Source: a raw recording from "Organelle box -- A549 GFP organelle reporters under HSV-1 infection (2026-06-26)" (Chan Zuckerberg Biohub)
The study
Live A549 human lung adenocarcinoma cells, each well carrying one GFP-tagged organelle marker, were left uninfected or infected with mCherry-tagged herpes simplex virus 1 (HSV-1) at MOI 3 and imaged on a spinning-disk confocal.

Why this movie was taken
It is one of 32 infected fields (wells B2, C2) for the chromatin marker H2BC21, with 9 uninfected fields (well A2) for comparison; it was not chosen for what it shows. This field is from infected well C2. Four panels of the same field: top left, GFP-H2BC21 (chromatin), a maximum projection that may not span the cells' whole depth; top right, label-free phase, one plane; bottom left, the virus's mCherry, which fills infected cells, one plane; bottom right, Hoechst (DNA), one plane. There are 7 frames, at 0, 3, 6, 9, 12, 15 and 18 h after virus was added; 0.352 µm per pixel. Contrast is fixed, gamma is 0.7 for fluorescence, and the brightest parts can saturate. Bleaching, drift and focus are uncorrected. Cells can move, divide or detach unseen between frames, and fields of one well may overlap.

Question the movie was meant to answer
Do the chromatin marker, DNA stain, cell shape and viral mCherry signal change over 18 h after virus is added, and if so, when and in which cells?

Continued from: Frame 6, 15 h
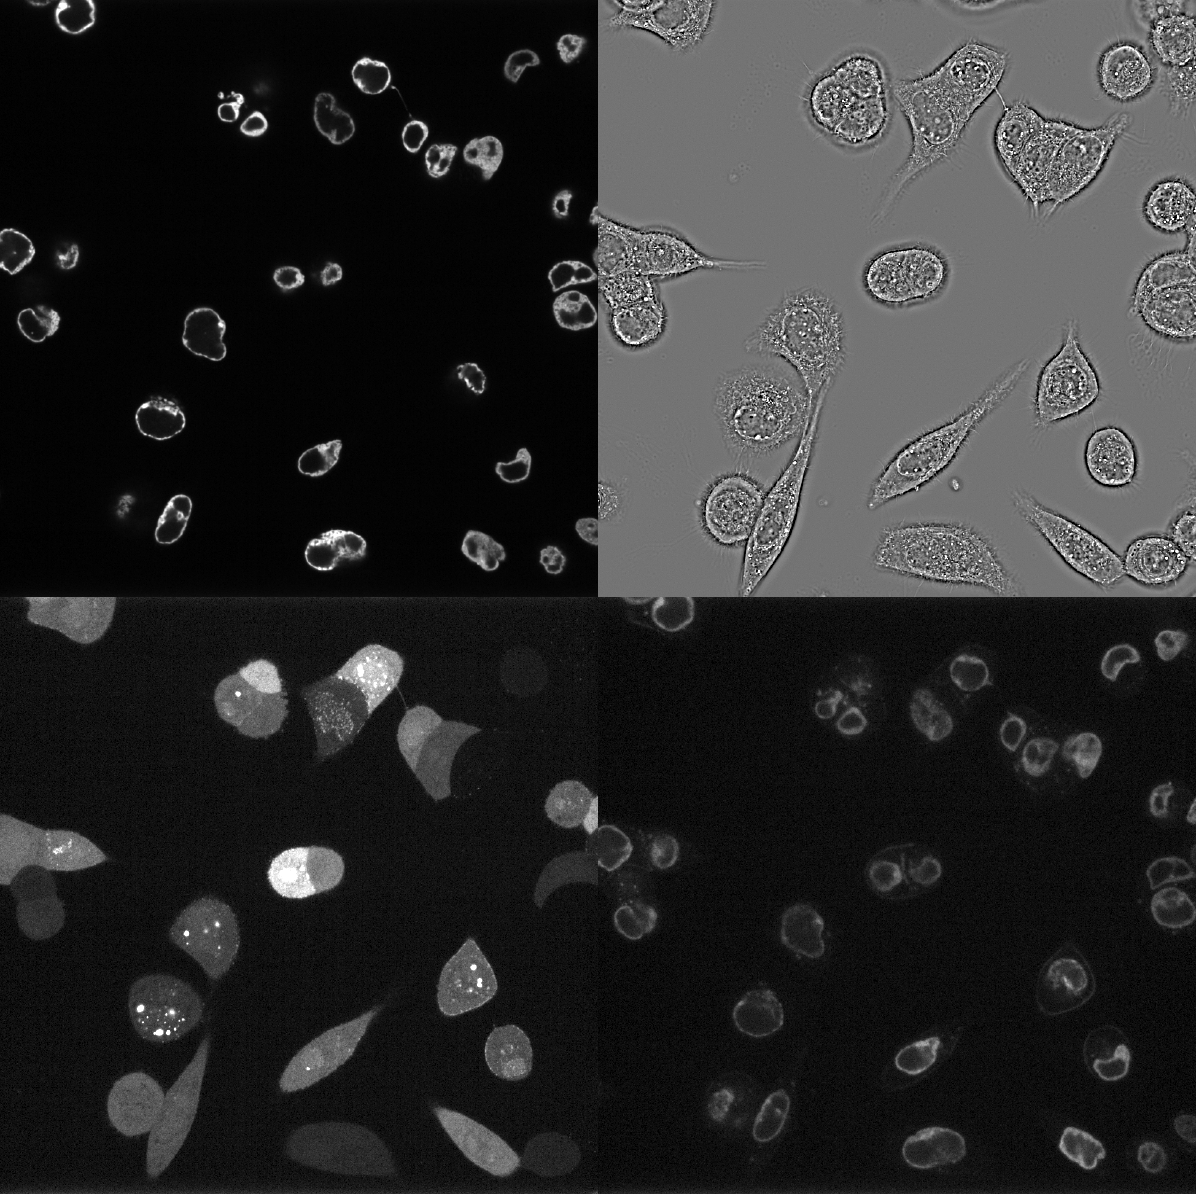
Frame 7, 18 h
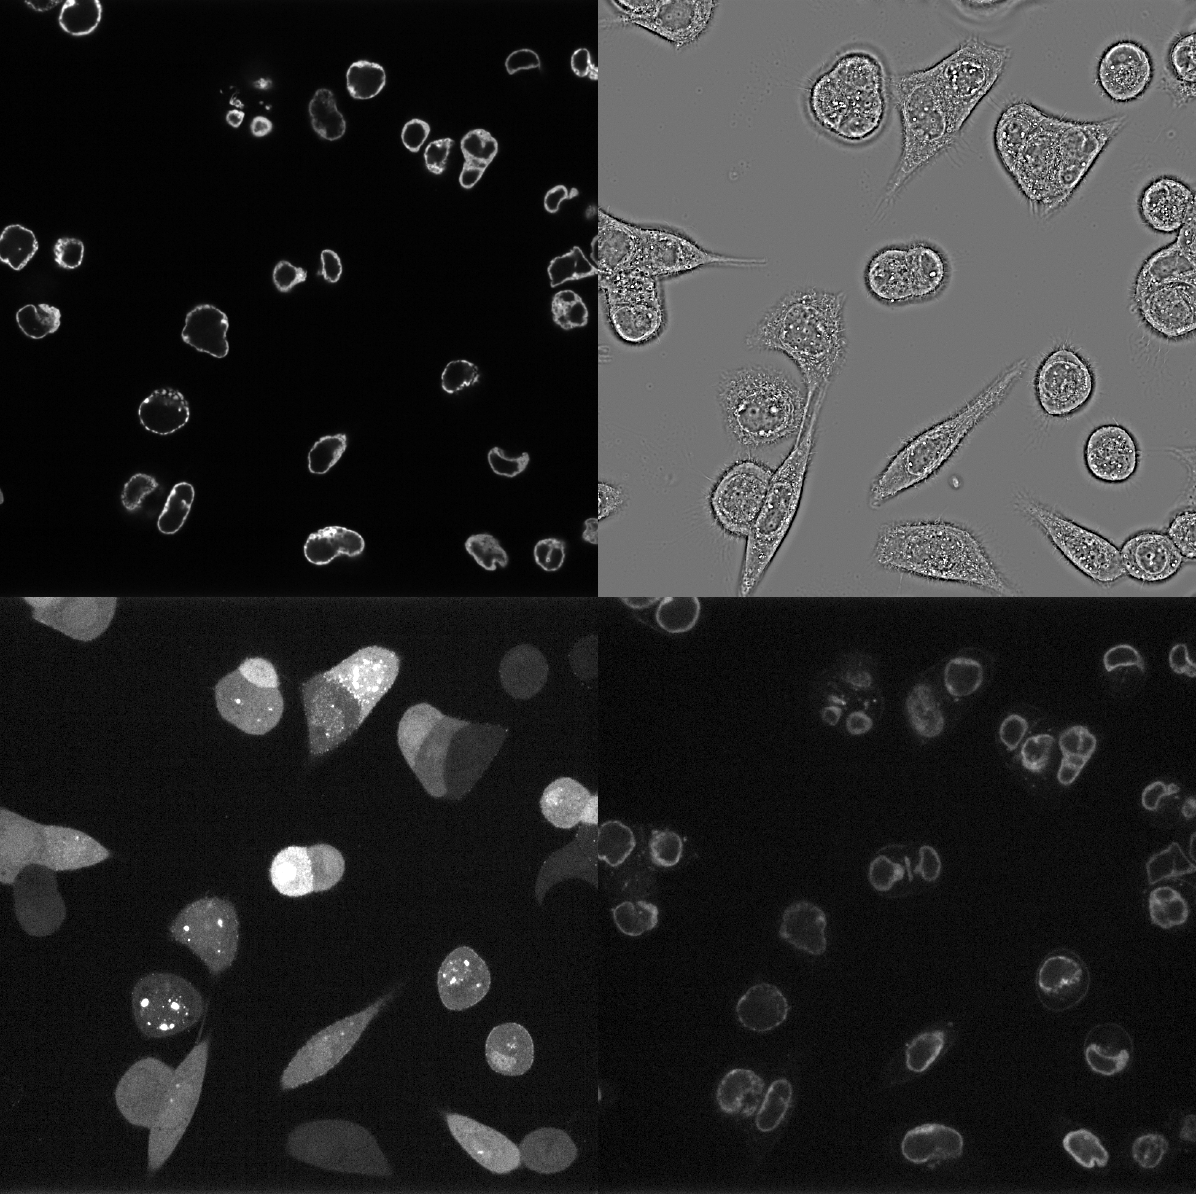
The virus is finishing its takeover of the late nuclei. In the right-hand cell of the upper-right trio, which had voids and a trace of mCherry at 15 h, H2BC21 and Hoechst now outline a hollowed, two-lobed nucleus and mCherry is clear. The rounded cell above it is brighter, its chromatin now a thinner shell. In the once half-cleared left nucleus, the cap has thinned into a beaded rim, as expected if the merged compartment keeps pressing outward. The right-edge cell bordered by a crescent still has voids without detectable mCherry, so reporter can lag reorganisation by hours or fail to appear.

In the tight upper-left trio, the faint mCherry border between the two dimmer cells has gone. The dimmer one had been catching up since 9 h, so equal expression with overlapping edges could explain this, as could fusion, which HSV-1 glycoproteins can cause. Nuclear fragments persist there. The stacked pair at left also lost its sharp step, but a gentle brightness gradient remains, which does not fit free mixing. The central pair keeps its boundary.

The teardrop cell at right has rounded, while infected spindle cells remain elongated. The strand and its H2BC21 thread have gone, probably broken or retracted. In the middle spindle, the chromatin heap has flattened into a rim, so it was temporary.

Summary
HSV-1 turns the host nucleus into a site for viral replication and displaces the cell's chromatin as it does so. At 0 h, H2BC21 and Hoechst showed mottled interphase chromatin, with no viral mCherry. By 3 h, the central pair and the spindle cell below had chromatin rims and faint mCherry, while a cell near the top divided. At 6 h, many more nuclei held voids, crescents or rims, including both daughters of that division. Between 9 and 15 h, separate voids became single cavities as chromatin bridges and bands thinned, and late nuclei followed. By 18 h, nearly every fully visible cell had reorganised chromatin and mCherry.

Histone and DNA moved together, so displacement fits better than histone loss alone. Replication compartments probably do the pushing, as seen with labelled compartments in Vero cells (PMC6832731), but no viral DNA was labelled here. Uneven timing may reflect viral dose, entry, cell state or later spread. Cells pulled in overall, covering about 65% of the field at 0 h, 49% at 6 h and 41% at 18 h, though individuals varied: some rounded and re-spread, while spindle cells stayed elongated. In the upper-left trio nuclei shrank and one broke up, but no widespread detachment was evident.

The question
Largely answered. Chromatin, DNA pattern and mCherry change first in three cells at 3 h, in many by 6–9 h and in nearly all by 18 h. In three uninfected fields no measured nucleus hollowed, mCherry stayed at background, cells spread and nuclei rose by roughly 50–75%, whereas nuclear number here stayed flat. Clearing precedes detectable mCherry in a few right-edge cells: partly cleared nuclei at 6 h, and at 15–18 h a cell bordered by a positive crescent that never gained signal. In the thin spindle cell and the right-hand cell of the upper-right trio, both changes first appear in one frame, so order is unresolved. Rounding can precede, follow or never accompany infection. Three-hour gaps and focus limit exact timing. Hoechst also dimmed in uninfected fields, so dimming cannot be read as DNA loss.

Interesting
1. The central pair had a bright mCherry seam at 6–9 h, and Hoechst marked the border from 9 to 18 h. Viral material may gather at the junction, where HSV-1 gE is known to accumulate (PMC11381400). Confidence is low: Hoechst also faintly outlined the whole pair, so membrane staining or folding could explain its part. Capsid and gE staining, electron microscopy and a gE-null virus would test this.

2. In the upper-left trio, the mCherry border between two cells faded and was gone by 18 h. Fusion is possible, but confidence is low, because the dimmer cell had nearly caught up by 15 h. Membrane labelling, z-stacks at short intervals and fusion-defective glycoprotein mutants would test it.

3. mCherry gathers over cleared nuclei: as fine puncta from 3 h, and as a diffuse excess from 12 h in the small rounded cell at lower right (about 1.4 to 1.5 times cytoplasm) and by 15–18 h in the left central cell. Overlap is convincing, its cause unknown. Photobleaching recovery and an inert fluorescent protein would separate binding from altered nuclear volume or permeability.

4. The cell that divided between 0 and 3 h left daughters joined by an H2BC21 thread, seen at 6, 12 and 15 h, yet both showed mCherry and clearing by 6 h. In another study 70% of dividing cells showed no additional viral gene expression after mitosis (PMC5676043). Frequent imaging would show whether virus entered before or after division.

